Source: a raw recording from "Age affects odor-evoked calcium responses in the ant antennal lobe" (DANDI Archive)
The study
The authors image calcium in the antennal lobe of living clonal raider ants (Ooceraea biroi) and ask whether odour coding differs between young, nurse-like workers (about two weeks old) and older, forager-like workers (about two months old). Ants received five general odorants, two alarm pheromones, or the paraffin oil solvent.

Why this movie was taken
It is one of many recordings in the collection, a solvent control: a 61-day-old clonal line B worker given paraffin oil alone, triggered from 2.4 to 7.4 s. GCaMP6s, expressed in Orco-positive olfactory sensory neurons, reports calcium in their axons in the glomeruli. Right antennal lobe, two-photon; up is lateral, right is anterior (the picture may be rotated or mirrored). Top row: mean of 4 planes 25-70 µm deep; bottom row: mean of 4 planes 85-130 µm deep. Left: fluorescence, contrast set per row. Right: dF/F against the first 3 volumes; dark grey is no change, brighter a rise, black a fall. 40 volumes, 1.21 s apart, 0 to 47.18 s; 0.385 µm per pixel. Only 8 of 33 planes are used, so other glomeruli are missed. Planes are aligned in x and y only; depth motion can cause flicker or mottling, and bleaching slow dimming.

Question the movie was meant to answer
Does fluorescence in the antennal lobe change during or after the solvent stimulus, and if so when and where?

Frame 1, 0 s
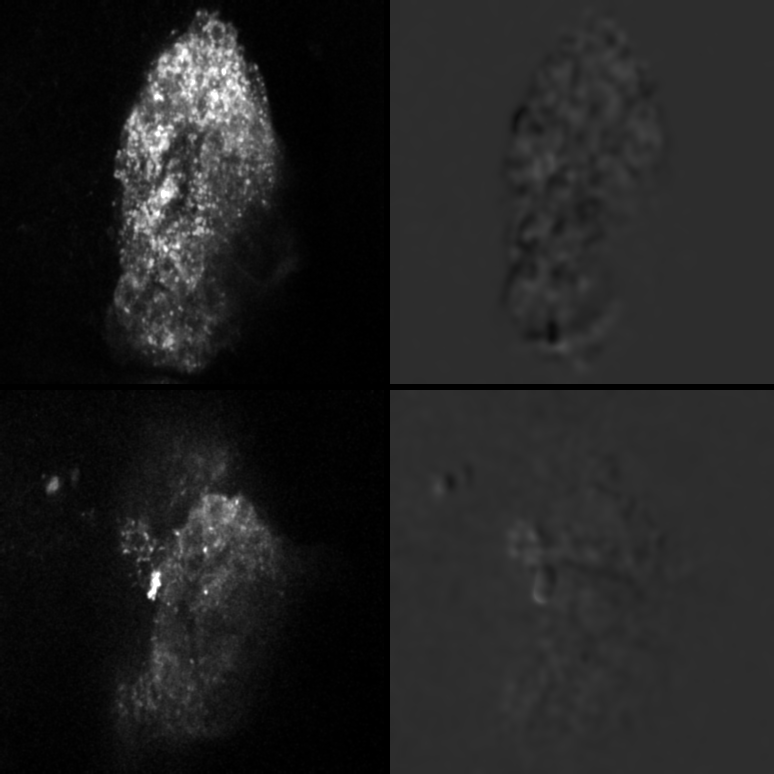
The antennal lobe is at rest before any stimulus, its sensory axons showing only baseline calcium. Olfactory sensory neurons (OSNs) in the antenna express an odorant receptor together with the co-receptor Orco, forming an odour-gated cation channel. In insects generally, axons of neurons sharing a receptor converge on one glomerulus, where they drive projection neurons and local interneurons; clonal raider ants have about 500 glomeruli. Odour-evoked spikes open calcium channels in the OSN terminals, so GCaMP6s here reports the lobe's input, not its output. The sensor's slow decay and the 1.21 s sampling hide individual spikes.

Resting GCaMP6s fluorescence fills the superficial lobe with punctate axonal neuropil, with hints of rounded glomeruli packed together and a dimmer central strip. The deeper lobe is fainter, probably partly from light scatter; an intense spot at its posterior edge could be strongly labelled axons or autofluorescent tissue. The dF/F is mottled near zero, as expected since this volume belongs to its own baseline, and thin paired dark and light edges suggest slight tissue movement rather than firing.

Paraffin oil carries the odorants in other trials. Delivered alone, it tests whether airflow, solvent traces or spontaneous activity excite these axons without an added odorant.

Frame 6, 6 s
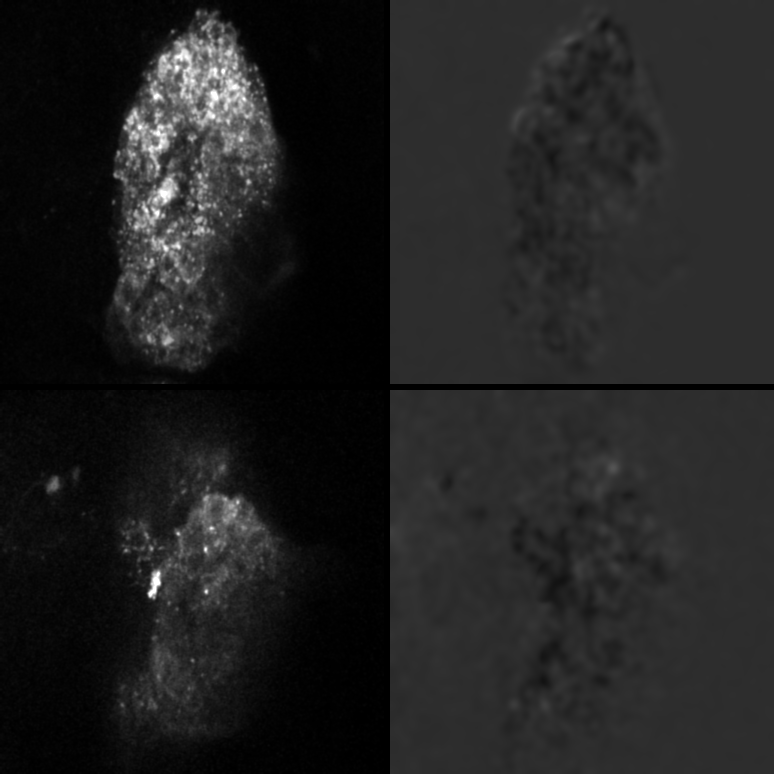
The OSN terminals show no clear solvent response 3.6 s after the trigger, long enough for GCaMP6s to report a strong input. Instead, dF/F dips slightly across the superficial lobe and much of the deeper lobe from about 4 s, while resting fluorescence keeps nearly the same pattern. Odour-driven calcium entry would be expected to brighten whole glomeruli, so this patchy fall is more likely a small depth shift, perhaps with some bleaching. A drop in spontaneous OSN firing is possible, but the thin bright rims around the superficial lobe favour movement.

The one local rise is weak, in faint neuropil at the lateral end of the deeper lobe. It peaks around 4-5 s and is already fading while the stimulus continues. The same place had dark and light edges before the stimulus, so tissue moving in depth probably explains it, although a brief, weak glomerular input to airflow or oil cannot be excluded.

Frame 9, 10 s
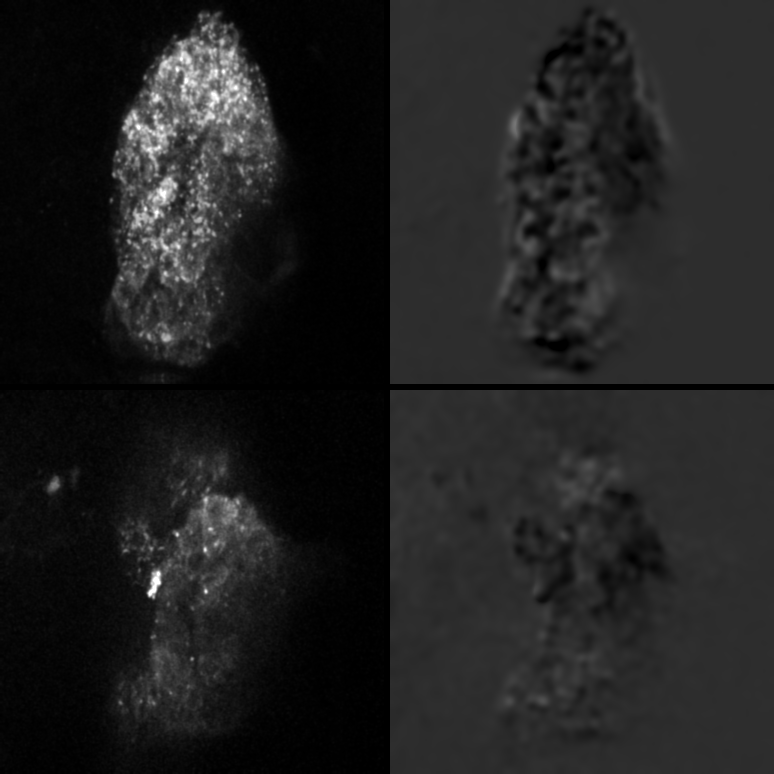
The antennal lobe mostly moves here rather than responding to the solvent, with the largest displacement at 10 s, after the stimulus ended at 7.4 s. The superficial OSN neuropil breaks into closely spaced rises and falls, with a bright rim along its posterior edge and a dark band at its medial end. Its resting puncta also change, so the focal planes now cut through different axon terminals. Calcium entry would brighten glomeruli without redrawing their outlines. The deeper lobe dims anteriorly while its medial part brightens slightly, suggesting a tilt or deformation. Head muscle or gut contractions could cause this, but neither is visible.

The faint lateral deep neuropil brightens again, most strongly at 8 s, then turns weaker and more diffuse; its earlier fading was therefore not the end of the signal. A weak offset response is possible, but its altered texture at 10 s and the surrounding displacement favour movement.

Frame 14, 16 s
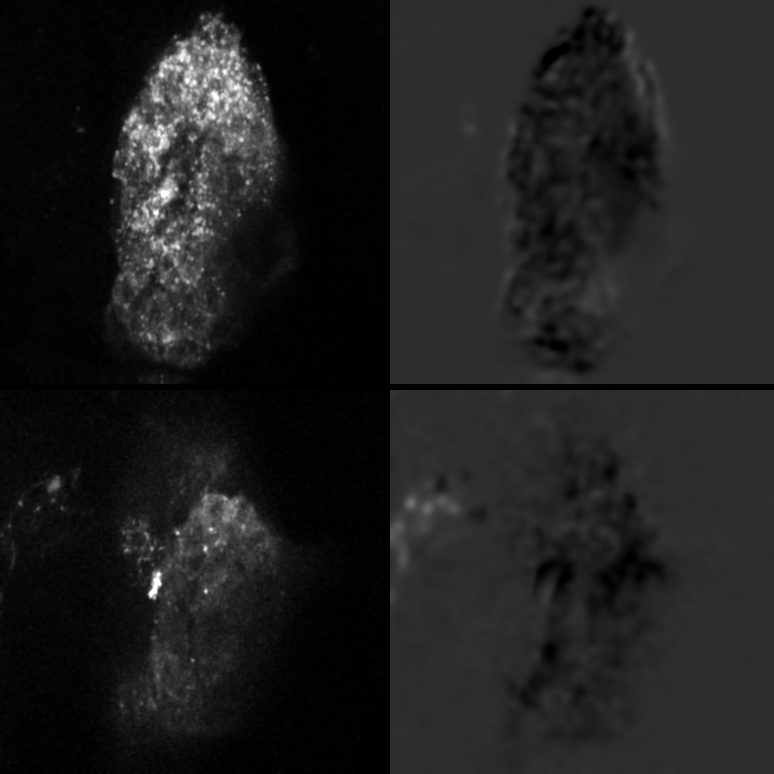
The antennal lobe still shows no calcium response to the solvent, 8-9 s after the stimulus ended; the tissue shifts again instead. The lateral deep neuropil weakens at 11 s, brightens at 13 s, then falls below baseline by 16 s, along with the medial deep neuropil. These reversals are poorly timed for an offset response, which should decay after one rise, and fit axon terminals moving in and out of focus. In the superficial lobe, the coarse mottling of 10 s relaxes into a more even dip edged by thin rims, so the tissue has partly settled but not returned to its baseline position.

The strongest rise lies outside the lobe: a chain of puncta posterior to the deep neuropil, faint at 12-13 s, then distinct at 16 s as the lateral neuropil dims. OSN terminals are not expected there, so this is probably autofluorescent or labelled tissue entering the planes, perhaps trachea or neighbouring head tissue, although its identity cannot be told.

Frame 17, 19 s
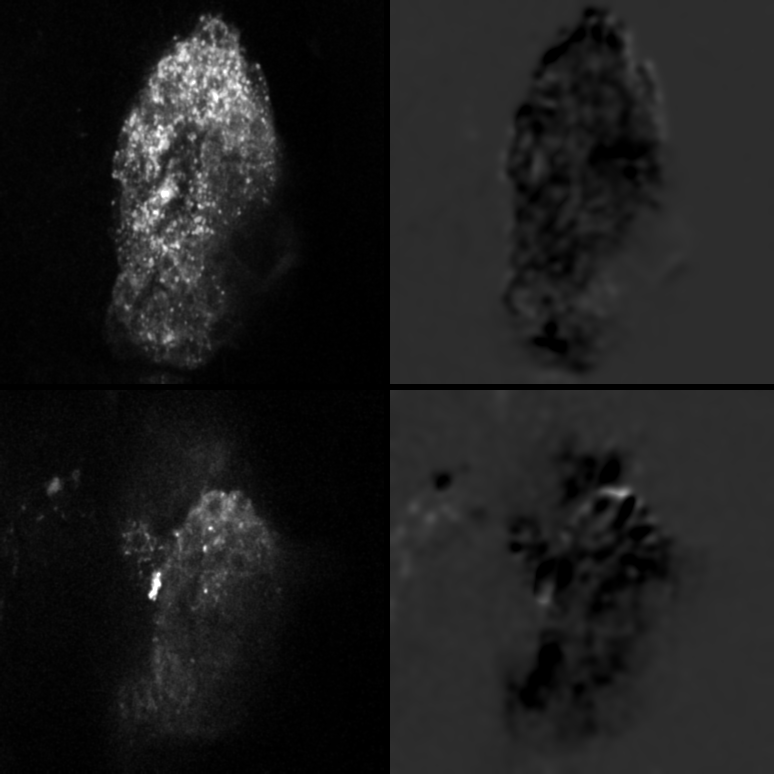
The antennal lobe still shows no solvent-evoked calcium rise, almost 12 s after the stimulus ended. The tissue holds fairly steady from 16 to 18 s, then shifts abruptly at 19 s. Within one volume, the medial deep neuropil falls from about 7% to 15% below baseline and the lateral part from about 11% to 16%, while a narrow bright arc appears along the lateral margin beside dark patches. A small isolated body posterior to the lobe, probably not OSN neuropil, dims by about 8 points in the same volume. A pause in OSN firing should fade more smoothly through GCaMP6s's slow decay, and would create neither paired edges nor dimming outside the lobe.

The intense posterior spot brightens at its medial end while the lobe's margin brightens laterally, so the deep tissue is probably tilting or stretching, which alignment in x and y cannot correct. The superficial axons rearrange their mottling about as strongly but lose only about 2 points of brightness, so the whole lobe moves, with different effects at the two depths. A patch at their anterior margin now dims most, to about 22% below baseline. The puncta posterior to the lobe fade over the interval, supporting the earlier reading that they had drifted into the planes.

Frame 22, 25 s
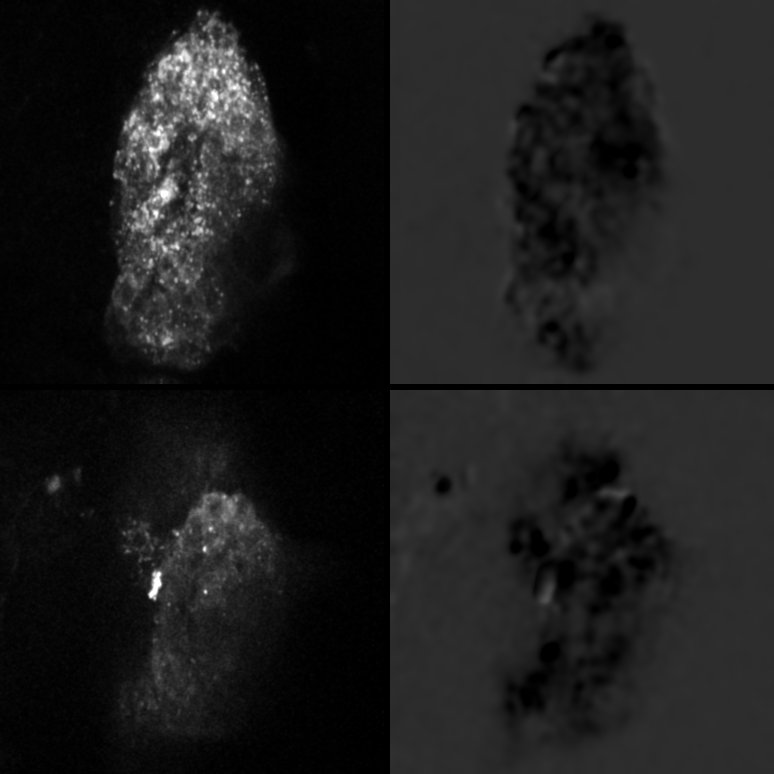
The antennal lobe shifts back and forth, with no sustained calcium rise up to about 18 s after the solvent ended. The lateral and medial deep neuropil, 15-19% below baseline at 21 s, recovers most of the way by 22-23 s, to about 4-5% below it, with only scattered puncta brighter than before. Both parts dim again at 24 s and are 14-18% down by 25 s. Such recovery shows that these axons have not simply bleached, and it weakens a lasting drop in OSN firing as the explanation for their dip.

A brief spontaneous burst could produce a small rise, but the two ends of the deep lobe recover together while its anterior part stays dark and the superficial axons become more coarsely mottled at 22 s. This fits tissue rocking between positions, probably driven by muscle or gut contractions. The superficial lobe then returns to a more even dip, to which bleaching could still contribute. The puncta posterior to the deep lobe have almost gone, as expected if they are leaving the planes.

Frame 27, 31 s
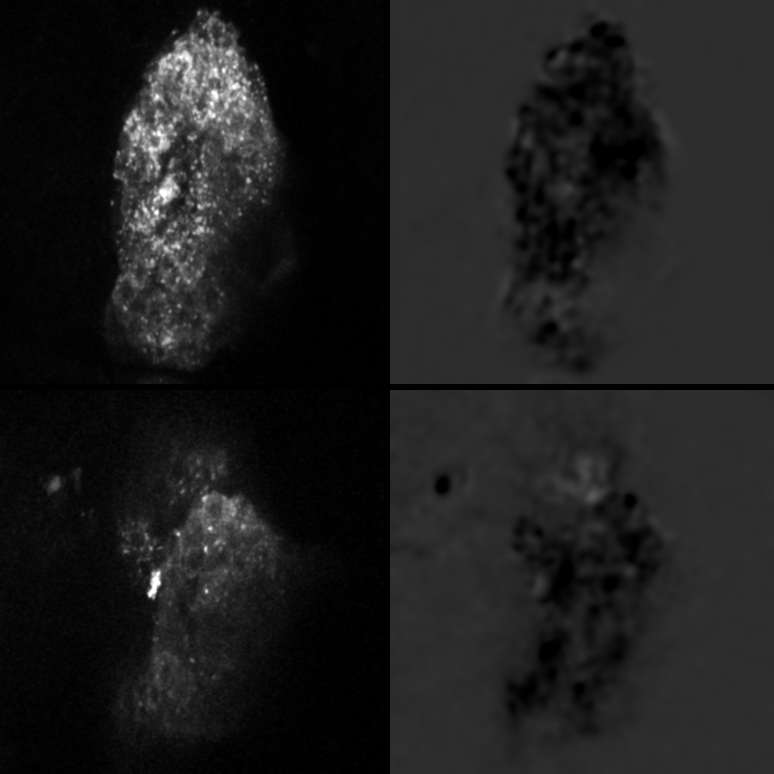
The antennal lobe keeps rocking, and no calcium response to the solvent emerges by 24 s after it ended. The lateral deep neuropil jumps within one volume from about 18% below baseline at 25 s to near baseline, with some puncta above it, at 27-28 s. It falls to about 7% below at 29-30 s, then returns to baseline at 31 s. With each rise its puncta stand out from previously diffuse fluorescence, as expected if axon terminals move into focus.

This is the patch that rose weakly during and just after the stimulus. Its repeated returns long afterwards make a solvent-locked response there less likely. At 27-28 s the medial deep neuropil also recovers, from 14% to about 7% below baseline, and the small isolated body posterior to the lobe partly recovers too. A shared change that includes a structure outside the OSN neuropil points to movement. At 31 s the lateral patch rises alone while the medial part dims, so spontaneous bursts in a few glomeruli, or a change of tilt, remain possible.

The superficial axons keep their dip, deepest anteriorly. The isolated body stays dim overall, which points to displacement or bleaching rather than reduced firing.

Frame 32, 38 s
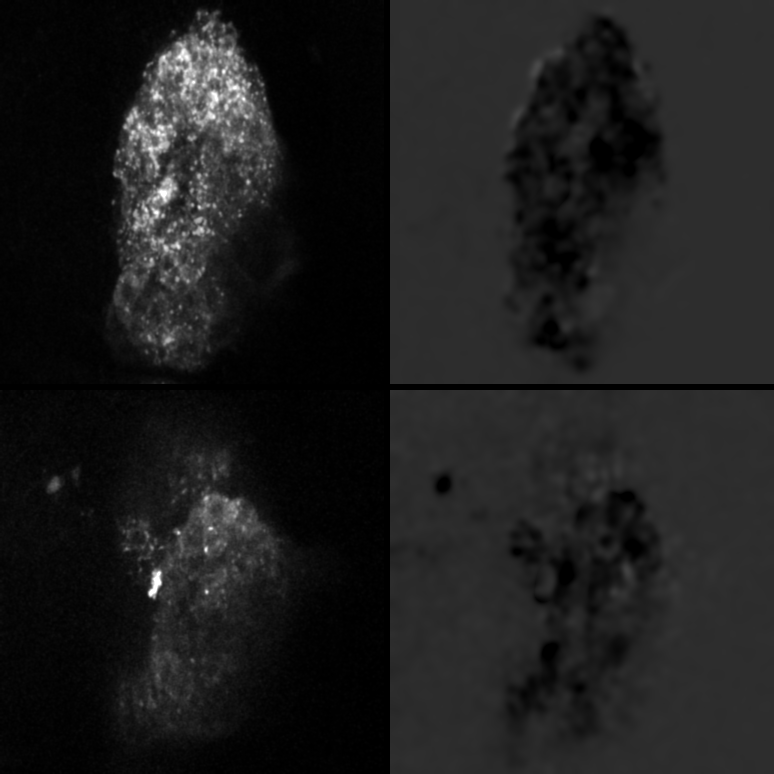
The antennal lobe continues to rock, with no solvent-locked calcium rise up to 30 s after the stimulus ended. The lateral deep neuropil hovers about baseline at 31-33 s, with its brighter puncta fading by 34 s. It drops to about 12% below baseline at 35 s, rises to about 4% above at 36 s, and is nearly back to baseline at 38 s. The superficial lobe moves too: a patch in its medial part brightens at 33 s, its mottling changes abruptly by 34 s, and a crescent appears along the medial part's anterior edge at 36 s, beside a sharp dark band.

Repeated input to the same superficial glomeruli should brighten the same neuropil each time, so these shifting patches fit tissue motion better. The deep patch is less decisive, because much the same puncta return there, as either repeated focusing or repeated firing would produce. A small patch of anterior deep neuropil has also climbed, from about 10% to 3% below baseline by 38 s, while its surroundings stay dark; its cause is unclear.

At 35 s the superficial puncta match their resting pattern closely, yet are about 17% dimmer. Bleaching therefore explains most of this steady loss better than lasting displacement, though reduced resting OSN activity cannot be separated from it. The loss remains deepest anteriorly.

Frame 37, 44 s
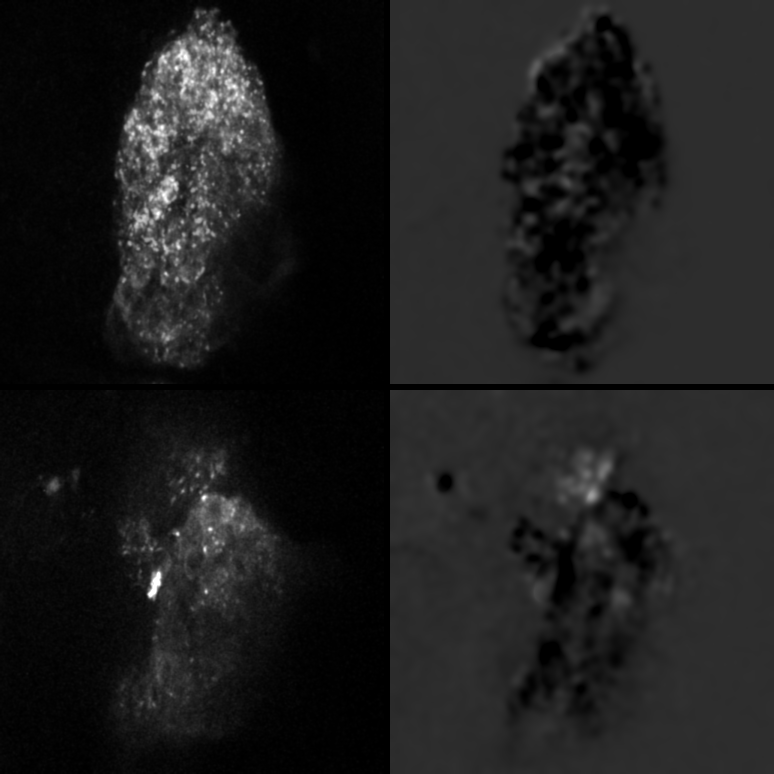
The antennal lobe shows its clearest late rise here, but 33-37 s after the solvent ended, far too late for a stimulus-locked response. The lateral deep neuropil is about 5% below baseline at 39 s, climbs to about 17% above it at 42 s, and is still about 12% up at 44 s. Its puncta sharpen as they brighten and their pattern departs from rest, which fits structures coming into focus. A neighbouring posterior cluster blurs by 40 s but then recovers slightly as the lateral patch climbs, so a simple seesaw tilt does not explain the rise.

Spontaneous OSN firing is harder to dismiss than before, because the patch climbs over several volumes while the superficial axons, the medial deep neuropil and the isolated posterior body hardly change until 42 s. The superficial lobe becomes coarsely mottled only at 44 s, with a faint crescent along its medial anterior margin, showing that it moves then. Since this deep patch has repeatedly risen and fallen with the same puncta, local movement in depth remains the likelier explanation, perhaps with some spontaneous calcium activity mixed in.

A compact spot in the anterior deep neuropil also climbs steadily from just below baseline to about 3% above it and holds there, surrounded by darker neuropil. Its slow, lasting rise could be calcium in one glomerulus or a structure drifting into focus.

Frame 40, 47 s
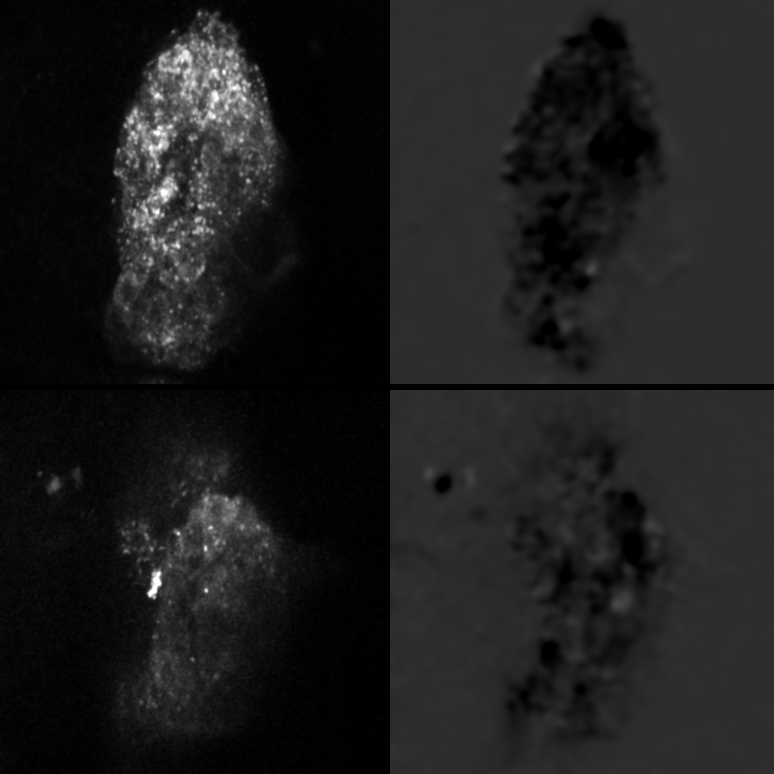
The antennal lobe ends the recording without a solvent-evoked calcium rise, almost 40 s after the stimulus ended, and the late lateral signal does not last. The lateral deep neuropil drops from about 12% above baseline at 44 s to 3% below at 45 s, returns to about 5% above at 46 s, then falls to 9% below at 47 s as its puncta blur. The first drop coincides with the largest rearrangement of superficial mottling in the recording. Decaying calcium should return GCaMP6s smoothly toward baseline, not reverse and then undershoot within one volume, so this weakens the spontaneous-firing explanation for the climb to 44 s.

The neighbouring posterior cluster brightens and fades in step with the lateral patch at 46 and 47 s, and so does the small isolated body behind the lobe, which gains bright flanks around its dark centre. Changes shared with a structure that is probably not OSN neuropil point to common movement. The compact spot in the anterior deep neuropil instead keeps its slight rise to the end, unaffected by these swings; whether it is calcium or a lasting change of focus remains open.

The superficial axons settle from coarse mottling into their lasting dip, about 17% below resting fluorescence and deepest anteriorly. In these planes, the solvent alone therefore drives no detectable OSN input; weak responses hidden by motion, or in unsampled glomeruli, remain possible.

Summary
Olfactory sensory neurons (OSNs) carry odour signals from the antenna into the glomeruli, where spikes open calcium channels in their terminals. GCaMP6s therefore reports the lobe's sensory input, smoothed by slow sensor decay. At 0 s the axons show resting fluorescence and only mottled dF/F. During the solvent stimulus (2.4-7.4 s) no clear rise in whole glomeruli appears; from about 4 s the superficial axons begin to dim, and the lateral deep neuropil rises weakly, by about 9%. By 10 s puncta change and paired bright and dark edges appear, so tissue movement dominates. An abrupt shift of the whole lobe follows at 19 s. The lateral deep neuropil then swings repeatedly from well below baseline to near or above it, including at 22-23, 27-28, 31-33 and 36 s. Its clearest late rise, to about 17% at 42 s, reverses by 47 s. The superficial axons lose about 17% of their fluorescence by 35 s and stay there. At 35 s their resting pattern is nearly intact, so bleaching is the likeliest main cause; lower resting activity cannot be excluded.

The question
Fluorescence changes during and after the solvent, but no convincing solvent-evoked calcium rise appears in the sampled OSN axons. The lateral deep neuropil rises weakly at 4-5 s and again, by about 14%, at 8 s, but similar rises recur long after the stimulus, so solvent timing does not explain them well. In this ant's ethylpyrazine recording, one anterior deep glomerulus rises by about 50% at 10 s and 90% by 20 s; the matching place here stays within about 3% of baseline during the solvent and then dims. The superficial lobe darkens, with mottling and edge pairs at 10 s and a more even loss at 25, 35 and 47 s. Two other ants given paraffin oil also dim slowly. The movie answers partly: it argues against a strong, widespread response in these planes, but motion could hide weak input. One trial cannot exclude responses in unsampled glomeruli.

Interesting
1. The lateral deep neuropil brightens and dims irregularly every few seconds, often in step with other deep neuropil and with an isolated body outside the lobe. In this ant's ethanol recording the same patch rises by about 50% and returns to baseline in the next volume, faster than slow GCaMP6s decay would suggest. Movement is likeliest, perhaps from muscle or gut contractions; spontaneous OSN bursts are less likely, though from 40 to 42 s the patch climbs while other tissue stays steady. I am fairly confident of movement, not of its source. Co-expressing a calcium-insensitive red protein and filming mouthparts would separate these.

2. A patch at the anterior superficial margin dims more than its neighbours from 19 s, about 22-24% against a lobe median of 12-14%. Uneven displacement or bleaching is likeliest; falling spontaneous firing or presynaptic inhibition, which GABA receptors provide in fly OSN terminals (PMC4994068), is possible. Confidence in the dimming is high, in its cause low. Trials without stimulus at several laser powers, with full-depth alignment, would test this.

3. A small patch in the anterior deep lobe climbs from about 10% below baseline at 35 s to slightly above it by 41 s, settles into a compact spot slightly more medially, and stays up to 47 s while neighbouring neuropil is dark. It does not follow the lateral patch's swings and does not lie at the ethylpyrazine-responsive glomerulus. It could be slow spontaneous input to one glomerulus or another structure drifting into focus. My confidence is low. Longer, faster volumetric recordings could show whether it repeats within glomerular borders.

